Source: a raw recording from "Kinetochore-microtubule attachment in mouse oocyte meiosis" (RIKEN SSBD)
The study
The authors ask how attachments between kinetochores and spindle microtubules are regulated in place and time during meiosis I in mouse oocytes, looking at Aurora B/C kinases and the phosphatase PP2A.

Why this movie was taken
It is one of a set of long recordings of oocytes, each expressing one PP2A regulatory subunit (B56, B55 or PR72) fused to three mEGFPs, so that the subunits can be compared. It was not chosen for what it shows and may be uneventful. This oocyte expresses the B56 fusion (subunit given by the folder name); no drug or other treatment is recorded. Left panel: confocal fluorescence, maximum projection of 17 planes 1.5 µm apart, so depth is lost; green is the B56 fusion, magenta is H2B-mCherry (chromosomes). Right panel: transmitted light, middle plane only. 66 frames, about 15 min apart, 0 to 975.9 min; the stage at the first frame is not recorded. 0.068 µm per pixel, field 30 µm. Whole-field jumps are probably the microscope re-centring. Images are smoothed, gamma 0.8, with fixed contrast per channel for this movie alone; a weak channel can show mostly background. Bleaching is uncorrected. One frame is missing and black.

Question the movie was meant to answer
Where is the B56 fusion relative to the chromosomes, and does its distribution or brightness change over time?

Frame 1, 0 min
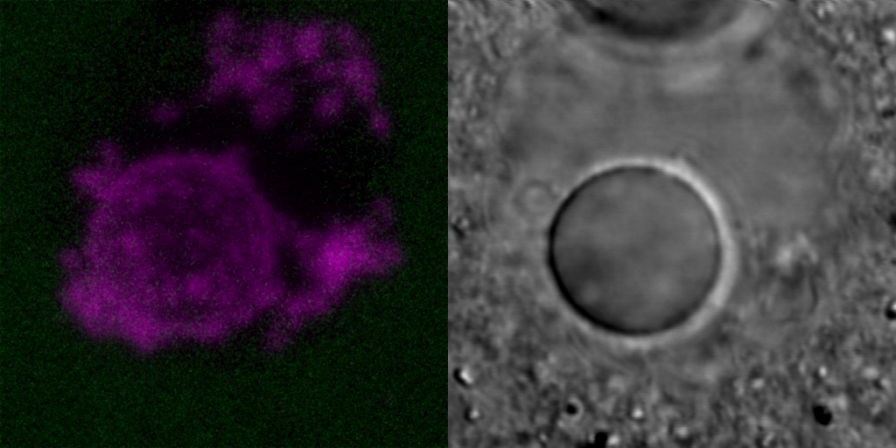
This mouse oocyte is still arrested in prophase I, before nuclear envelope breakdown. Its germinal vesicle shows in transmitted light as a smooth, granule-free area within granular cytoplasm, holding a round nucleolus about 12 µm across. H2B-mCherry marks chromatin that is still largely decondensed: much of it wraps the nucleolus as a shell, and other patches lie apart in the nucleoplasm, probably near the envelope. No separate bivalents or spindle can be made out. The dark sphere at the nuclear margin may be an injection oil droplet, though I can't exclude another nuclear body.

Once meiosis resumes, as known from other work, the envelope breaks down, chromosomes condense into bivalents and a spindle assembles without centrosomes. Aurora B/C phosphorylates kinetochore proteins and destabilises microtubule attachments; PP2A carrying B56, which BubR1 helps recruit to kinetochores, opposes it so that attachments can stabilise. Shugoshin-bound PP2A-B56 also protects centromeric cohesin. The recording asks where and when this subunit gathers around chromosomes.

For now the B56 fusion is faint and diffuse in the cytoplasm, with the nucleus darker and no foci on chromatin. This suggests the envelope keeps most of it from the chromosomes, although the signal is close to background and low expression could hide a small nuclear pool.

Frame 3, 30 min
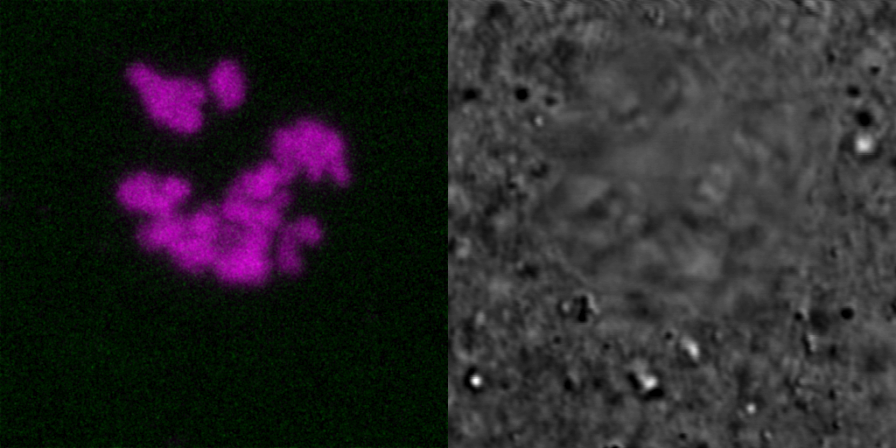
The oocyte has resumed meiosis: its nuclear envelope has broken down and its chromosomes are condensing. By 15 min the germinal vesicle outline and nucleolus had gone, and chromatin that had wrapped the nucleolus had drawn into a dense, lobed mass about 7 µm across, with a few outlying clumps. H2B-mCherry is much brighter, as expected when histones are packed into less volume, though new fusion protein could contribute. Rising CDK1–cyclin B activity, known to drive these steps, is the probable cause.

By 30 min the central mass has loosened into an arc of knobbly clumps, probably groups of bivalents. Early microtubules may be pulling them apart, but no spindle is labelled. A smoother cytoplasmic zone still surrounds them, so larger granules have not fully invaded the former nuclear space.

The B56 fusion remains near background without chromosomal foci. The former nuclear area is no longer clearly darker, consistent with mixing after breakdown, but entry alone has produced no detectable kinetochore enrichment.

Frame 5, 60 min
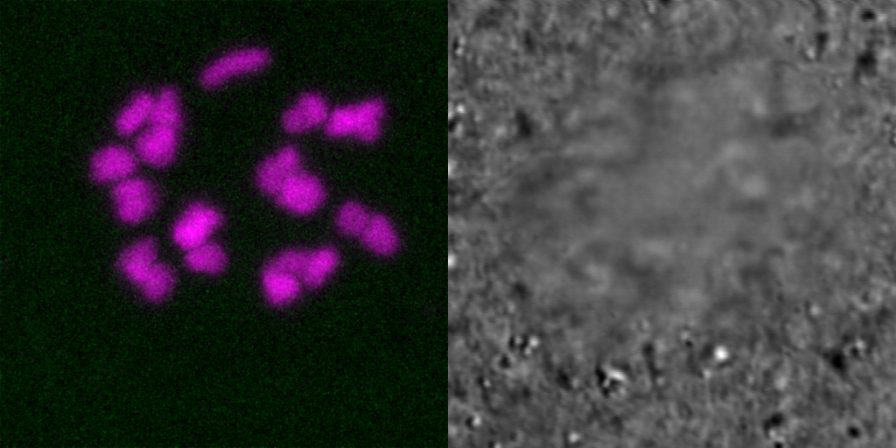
The oocyte has resolved its chromatin clumps into separate, compact bivalents and spread them outward, as expected in early prometaphase I. At 45 min they were still joined in knobbly groups. By 60 min most are distinct rods or paired lobes, and the set spans about 20 µm, up from about 16 µm at 30 min and 18 µm at 45 min. Condensin-driven compaction probably explains the smoother outlines. Mouse oocytes have 20 bivalents, but fewer can be counted here because some touch or overlap in projection.

Most bivalents now surround a largely open centre. In other mouse oocyte studies, a growing microtubule ball carries chromosomes to its surface, and the few apparently inside could lie above or below it. This fits outward transport better than the pulling I suggested earlier. The surrounding cytoplasm remains smooth, so large granules are still excluded, perhaps by the forming spindle.

The B56 fusion stays dim and diffuse, with no kinetochore foci. Individualised bivalents should make foci easier to detect, so any recruitment remains below detection.

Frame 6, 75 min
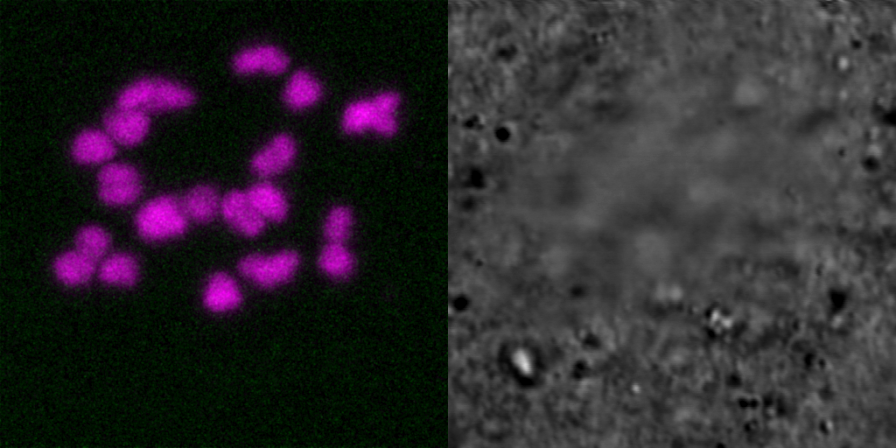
The bivalents are still in early prometaphase I, spreading slightly further apart while being reshuffled. The set widens from about 21 to 23 µm along its longer dimension, and several touching groups have loosened into separate bodies. I can now make out roughly 17 to 19, although some paired lobes may be two halves of one bivalent. The cross-shaped one at the edge keeps its form, as expected if a chiasma still holds its homologues together.

Most others have changed position or orientation, probably pushed by microtubules and motors without stable end-on attachment. A row now crosses the interior, yet could lie above or below a microtubule ball in projection, so the surface-transport idea is neither strengthened nor ruled out. No equatorial belt or plate has formed, and the smooth, granule-poor zone persists around the chromosomes.

The B56 fusion shows no chromosomal foci, even on well-isolated bivalents, and has not brightened.

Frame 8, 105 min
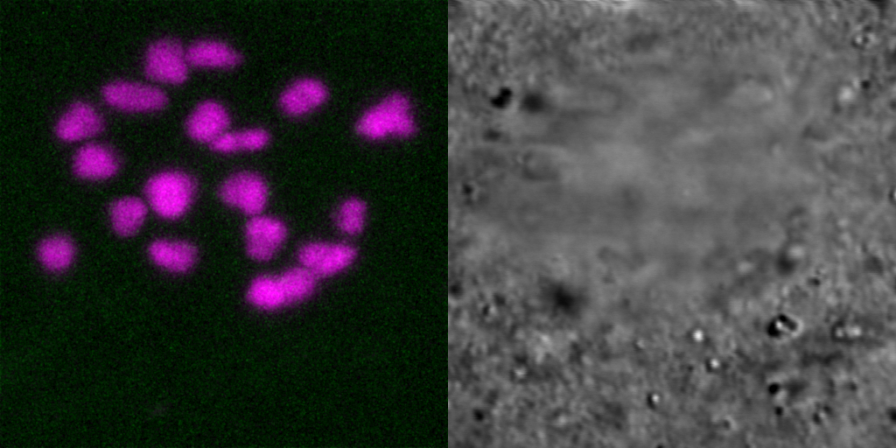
The bivalents remain in early prometaphase I, still separating and changing neighbours without congressing. By 105 min most stand apart, and the set is about 25 µm wide, up from 23 µm. The net widening comes after 90 min, partly because one bivalent moves outward at the margin. The cross-shaped bivalent stays at the opposite edge, now looking more compact or turned, while the interior row has broken up. Probably microtubules and motors are pushing bivalents along their arms, before stable biorientation. The even scatter would fit chromosomes on a microtubule ball seen in projection, but also chromosomes throughout its volume.

About 18 or 19 bodies can be counted. A faint one seen near the margin at 90 min was probably at the limit of the imaged depth, so a low count need not mean only overlap.

The B56 fusion may be slightly brighter throughout the cytoplasm, perhaps through continued translation, but the difference is no larger than its frame-to-frame swings. A few tiny spots on or beside bivalents now rise just above the noise, the earliest possible recruitment, though they are too few and faint to call kinetochore foci.

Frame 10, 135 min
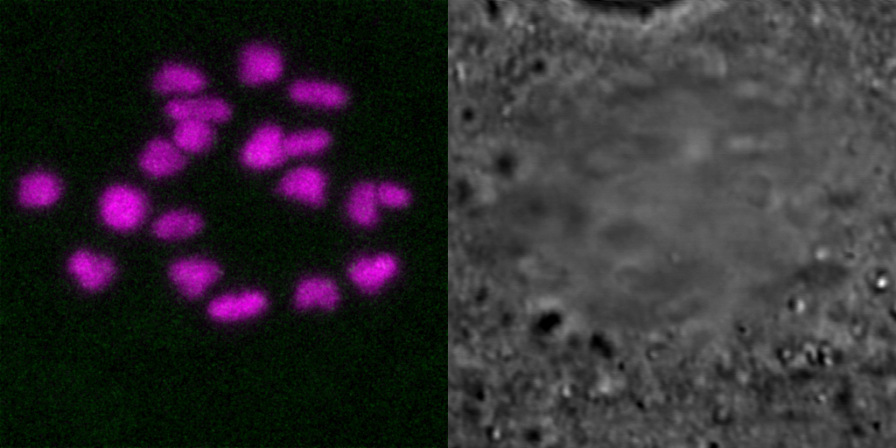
The bivalents remain in prometaphase I, still changing places rather than congressing, but by 135 min their long axes already share a direction, about two hours after envelope breakdown. Most elongated ones now lie roughly parallel, more tightly than at 105–120 min, so the microtubule mass has probably begun to acquire an axis. The set narrows from about 25 to 21 µm by 120 min, then reaches about 26 µm as bivalents reappear at its margins. The widening at 105 min was therefore probably not steady expansion. Movement of a few outliers, spindle rotation or shifts through the imaged depth could each explain such swings. The edge bivalent described as cross-shaped cannot be followed confidently.

Several bivalents form a loose arc around a chromosome-poor interior, within the granule-poor zone. This fits chromosomes carried toward the surface of a microtubule mass, and perhaps the start of an equatorial belt, but other bivalents remain scattered beyond the arc. Motors and lateral microtubule contacts probably still dominate. About 18 or 19 bodies remain countable.

The B56 fusion stays mostly diffuse, but a handful of faint spots now sit on bivalents or at their edges and none lie elsewhere. This is probably the start of recruitment to kinetochores or centromeres, although most bivalents still lack a spot.

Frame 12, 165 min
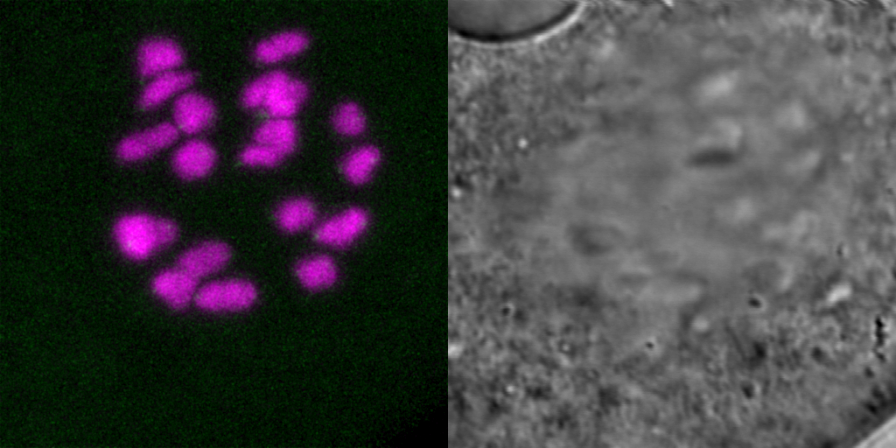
The bivalents are gathering into a more compact, ring-like array, still in prometaphase I, and most keep the shared orientation they had at 135 min. The set shortens along its longer dimension from about 26 to 21 µm by 150 min and 18 µm by 165 min, as outliers draw in, while its other dimension stays near 19 µm. Earlier widths swung too, but this decrease continues over two frames, and most bivalents now surround a chromosome-poor centre. This resembles the prometaphase belt described in other mouse oocytes, where chromosomes move along the surface of a still rounded spindle toward its future equator before they are stretched [PMC12457643]. Motors and lateral microtubule contacts probably do the gathering, although rotation of the array could also shorten its projection. Several bivalents still touch or overlap, and there is no plate.

The B56 fusion now gathers in definite foci. About 20 spots lie at bivalent tips or edges at 150 min and about 25 by 165 min, with almost none elsewhere in the cytoplasm, and the brighter ones are stronger at the second time. Those sites suit kinetochores or centromeres, where BubR1 could recruit PP2A-B56, though no kinetochore is marked. The cytoplasmic pool has not fallen, so the foci hold only a small share of it.

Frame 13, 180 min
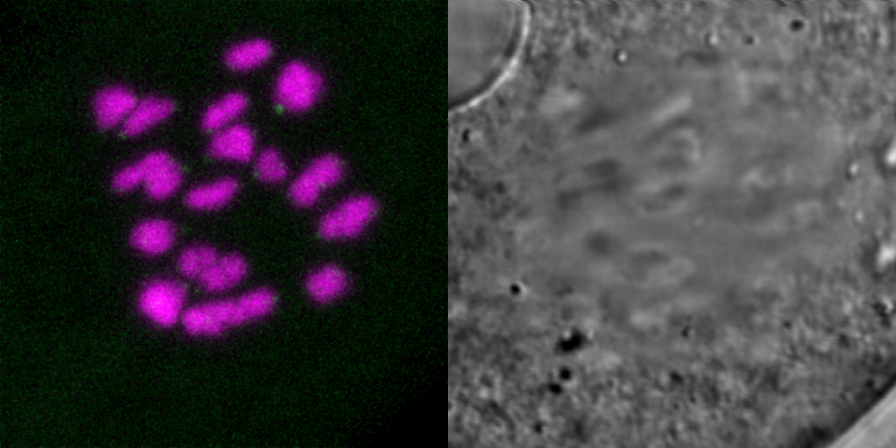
The bivalents keep the common orientation they already had and begin to turn together, still in prometaphase I. Most elongated ones lie with their long axes roughly parallel, and this shared direction has swung by about 20° since 150 min. The spindle is therefore probably becoming bipolar, with kinetochores starting to pull homologues toward opposite poles, although microtubules are unlabelled. Most of the pale and dark streaks in the granule-poor zone are the bivalents themselves, so they give no independent view of spindle fibres. The gathering has paused: the set spans about 19 by 20 µm, slightly more than before. Bivalents now also occupy part of the centre, so the ring is less clear than at 165 min, and there is no plate.

The B56 fusion is in more numerous foci, about 30 in all. One distinct spot sits beside an upper bivalent, and fainter ones mark rod tips, in a few cases both ends. Mouse chromosomes are telocentric, so paired tip signals fit kinetochores or centromeres, where BubR1 or shugoshin could recruit PP2A-B56. Some bivalents still lack a clear spot, and the cytoplasmic pool is little changed.

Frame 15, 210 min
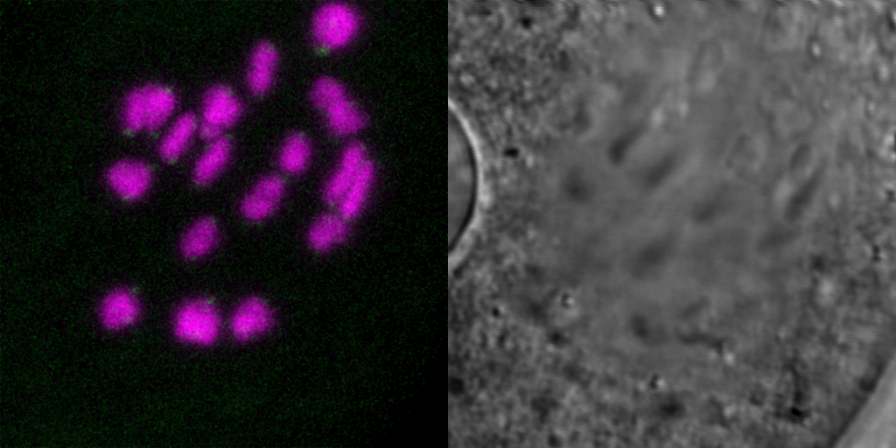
The bivalents keep a shared alignment while its direction turns, so the spindle has probably become bipolar but is not yet holding them at an equator. The long axes of most rods swing together by about 30° over the half hour, and many bivalents shift around the array in the same sense. The large sphere outside it, probably the oil droplet, drifts that way too, so the oocyte or its cytoplasm may have rotated as well as the spindle. At least one elongated body lies across the common direction, and compact round ones may be seen end-on.

The set lengthens from about 20 to 23 µm as bivalents spread outward at opposite ends, three of them separated by a gap. The gathering at 165 min was therefore not lasting congression.

The upper round bivalent keeps a B56 focus on its inward-facing side throughout, making noise an unlikely explanation there. Some 35–40 foci can now be found, so most bivalents carry at least one at a tip or edge. The brightest foci change little, but total B56 on the chromosomes rises above its surroundings as weaker sites fill in.

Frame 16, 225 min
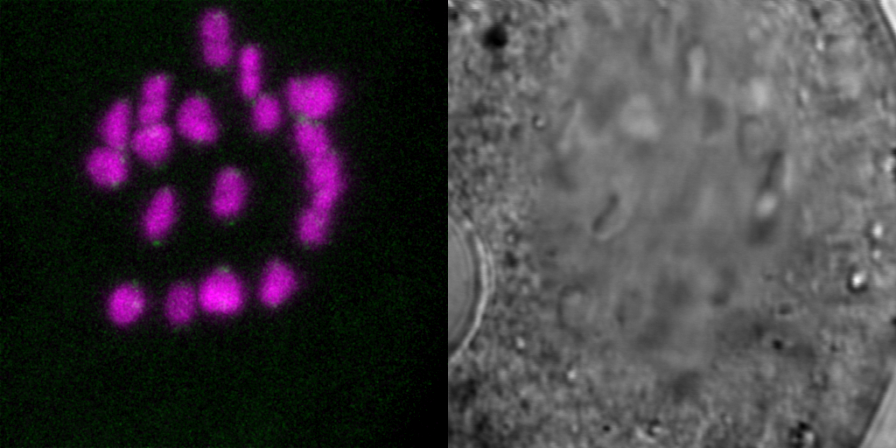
The bivalents keep their common orientation while the array turns again by roughly 15–20°. The large sphere moves about 7 µm the same way, strengthening the idea that much of the cytoplasm or the whole oocyte is rotating with the spindle. The stretched bivalents still fit a bipolar spindle pulling homologues apart, but they are spread along that shared axis rather than gathered at an equator. Several lie nearly end to end along one side, and a fourth, dimmer body now appears in the separated row, perhaps from outside the imaged depth. The set spans about 17 by 21 µm, only slightly tighter, and there is no plate.

B56 is brightest on the inward side of the large bivalent at one flank. A distinct focus also lies just beyond the tip of an interior rod, with a weaker spot beyond its neighbour. That offset suits kinetochores drawn outward from centromeric chromatin, possibly by microtubules. The brightest bivalent in the row also keeps a focus on its inward side. About 35 foci remain, as at 210 min, but they and the chromosomes as a whole carry somewhat more B56, while the cytoplasmic pool hardly changes. Local recruitment is therefore probably still growing.

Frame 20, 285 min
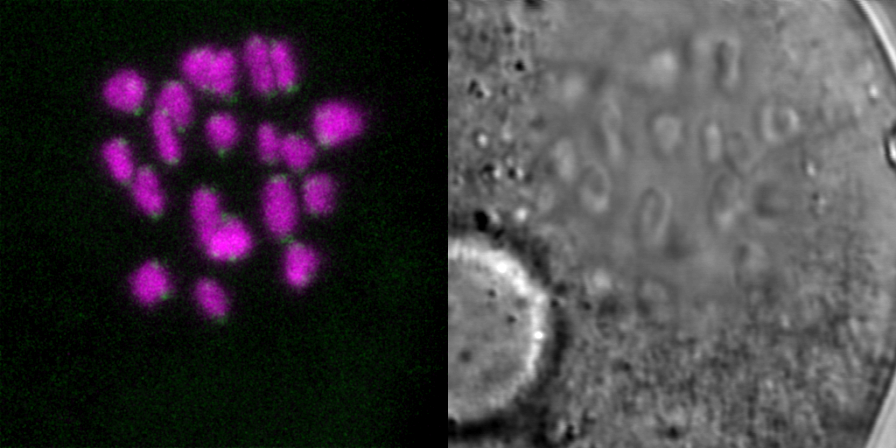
The bivalents are being pulled lengthwise along a common axis, still in prometaphase I. Between 240 and 270 min the rods turn together by roughly another 25°, then swing partly back by 285 min, so the rotation was not steady. One interior rod reaches about 5–6 µm long at 255–270 min, probably because its homologous kinetochores are under opposing pull while chiasmata hold them together. The bivalents are not congressing steadily: the array lengthens from 21 to about 25 µm by 255 min, then draws in to about 19 µm as its outliers return. No plate forms. About 19 or 20 bodies can now be counted, close to the full set of 20 bivalents. The nearest visible cortex is now about 14 µm from the centre of the array, against some 17 µm at 210 min, perhaps from spindle migration, although rotation could also bring it into view.

B56 recruitment clearly rises. The foci increase from about 35 to nearly 50, mostly at or just beyond tips along the shared axis and often at both ends, which strengthens the kinetochore or centromere interpretation. Total B56 on the chromosomes more than doubles between 225 and 285 min, while H2B-mCherry is steady and the cytoplasmic pool does not rise, so clearer orientation alone cannot explain it.

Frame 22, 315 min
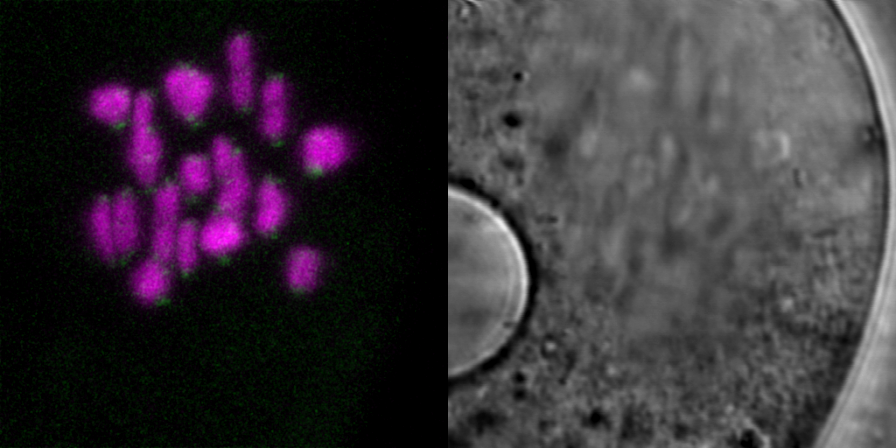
The oocyte is in prometaphase I, and more of its bivalents are now stretched along one spindle axis without collecting at an equator. At 285 min the rods varied more in tilt; by 300 min several interior ones lie almost parallel and reach about 5–6 µm, as only one did before, and they remain long at 315 min. This suggests opposing pull on homologous kinetochores is spreading to more bivalents, probably as end-on attachments become more common, though overlapping bodies may exaggerate some lengths. The array still spans about 18 µm in both directions, with a loose row of bivalents across its lower end breaking up between 300 and 315 min, so congression lags behind stretching.

B56 foci sit at or just beyond rod tips, and some isolated rods have one at each end, strengthening the kinetochore or centromere reading. The large rounded bivalent at the right margin shows one clear focus; its partner may be hidden or too faint. Neither the foci nor the cytoplasmic pool clearly brightens.

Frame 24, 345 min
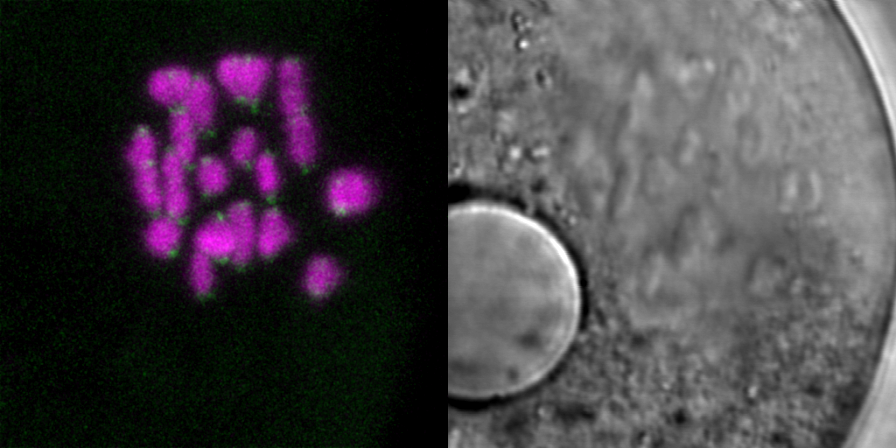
The bivalents are still sliding along the spindle axis without being held at an equator, so prometaphase I continues about 5.5 hours after envelope breakdown. The array lengthens from 18 to about 21 µm by 330 min as its most polar bivalent lags behind, then shortens to about 17 µm as that bivalent moves inward and lies end to end with a neighbour. Given earlier swings, this is not yet lasting congression. The interior stays sparsely filled, two bivalents remain apart on one flank, and no plate forms. Probably opposing pulls on homologous kinetochores are still unequal, so tension orients bivalents without centring them.

B56 foci persist at or beyond tips in all three frames, including both ends of a small interior rod at 345 min. Two close spots now lie beneath the large upper bivalent: perhaps sister kinetochores, or kinetochores of two overlapping bivalents. The foci brighten by about half, and B56 also spreads more visibly over the chromosome bodies, nearly doubling its total there while the cytoplasmic pool stays low. This fits the late build-up of PP2A-B56 at kinetochores reported in mouse meiosis I, which shifts the balance against Aurora B/C and stabilises attachments [PMC7072534]; attachment stability itself is not reported here.

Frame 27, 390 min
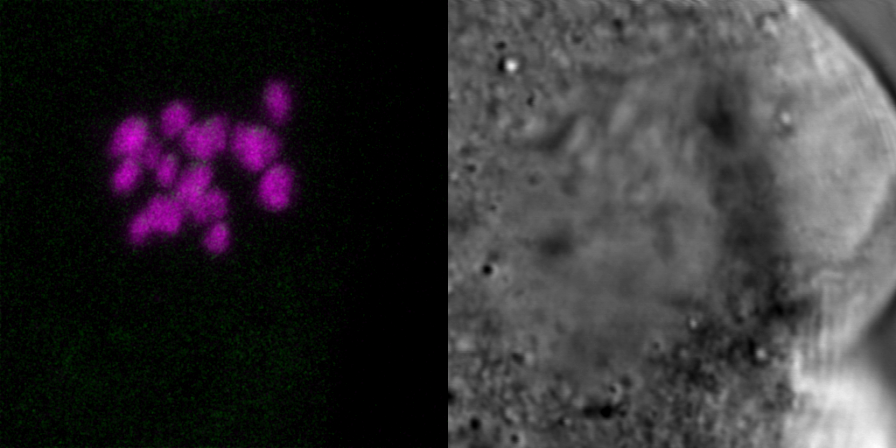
The oocyte has probably begun to separate its homologues by 390 min. Until 375 min the bivalents stay under lengthwise pull in prometaphase I and move closer together sideways. The larger flank bivalent joins the array by 360 min, and the set narrows from about 17 to 14 µm by 375 min, while rods tilt together and one lower bivalent still lies apart. No tight plate has formed. B56 foci persist at or beyond tips, slightly weaker than at 345 min.

At 390 min the view changes abruptly: 13 or 14 short, dimmer ovals span about 12 µm, and the droplet is gone. Total H2B-mCherry signal has fallen by half in one interval, and the ovals are about half the length of the bivalents, as expected if one set of segregated chromosomes remains in view. The other set is not visible, and bivalents turned end-on, with some lost above or below the imaged depth, would look similar, so separation is probable rather than seen. A smooth bulge now lies at the cell edge, without chromatin and with little B56 signal; it could be a cortical protrusion, but I cannot call it a polar body.

B56 foci drop sharply but do not vanish: a faint one remains on most ovals, usually single, which suits one kinetochore pair per segregating chromosome. Greater depth could account for part of the loss.

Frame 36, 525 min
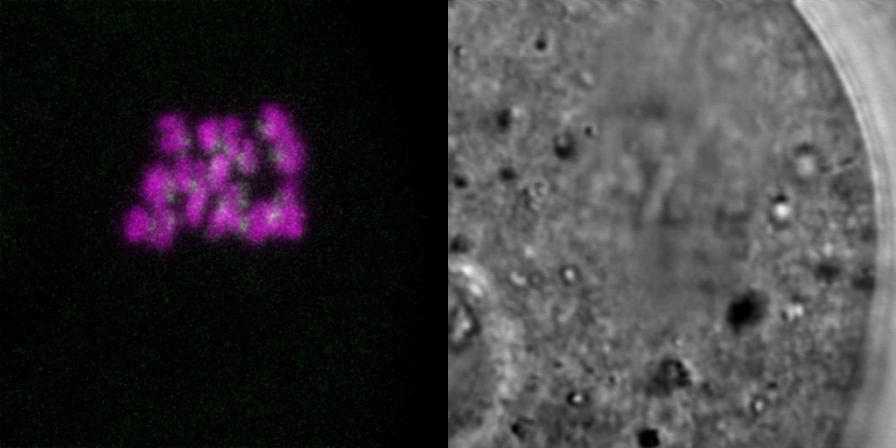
The oocyte has very probably completed meiosis I and begun meiosis II, although homologue separation itself is not visible. By 405 min its chromatin is already one dense ring about 8 by 10 µm, fitting a segregated set clumped in telophase and seen nearly end-on; its total H2B-mCherry stays at about half the earlier amount. The set loosens by 450 min. At 465 min a second, blurred chromatin mass appears beside a curved boundary, probably the first polar body, and by 480 min it lies well apart. The retained set scatters over more than 20 µm at 465–480 min as compact bodies, likely sister-chromatid pairs, then gathers to about 12 by 9 µm by 525 min. Streaks in the granule-poor zone suggest a re-forming spindle; there is no tight plate.

B56 shows no clear foci on the clumped chromatin at 405–435 min. Instead a bright patch lies off the chromosomes at 450–480 min, touching the second mass at 465 min. It is probably the midbody: two other oocytes with this fusion show B56 between the parting sets or beside the retained one, closing into a similar body. Faint chromosomal foci return by 450–480 min and strengthen through 495–525 min, mostly between paired lobes. This suggests renewed enrichment near centromeres or kinetochores, perhaps through shugoshin or BubR1, though orientation also affects detection.

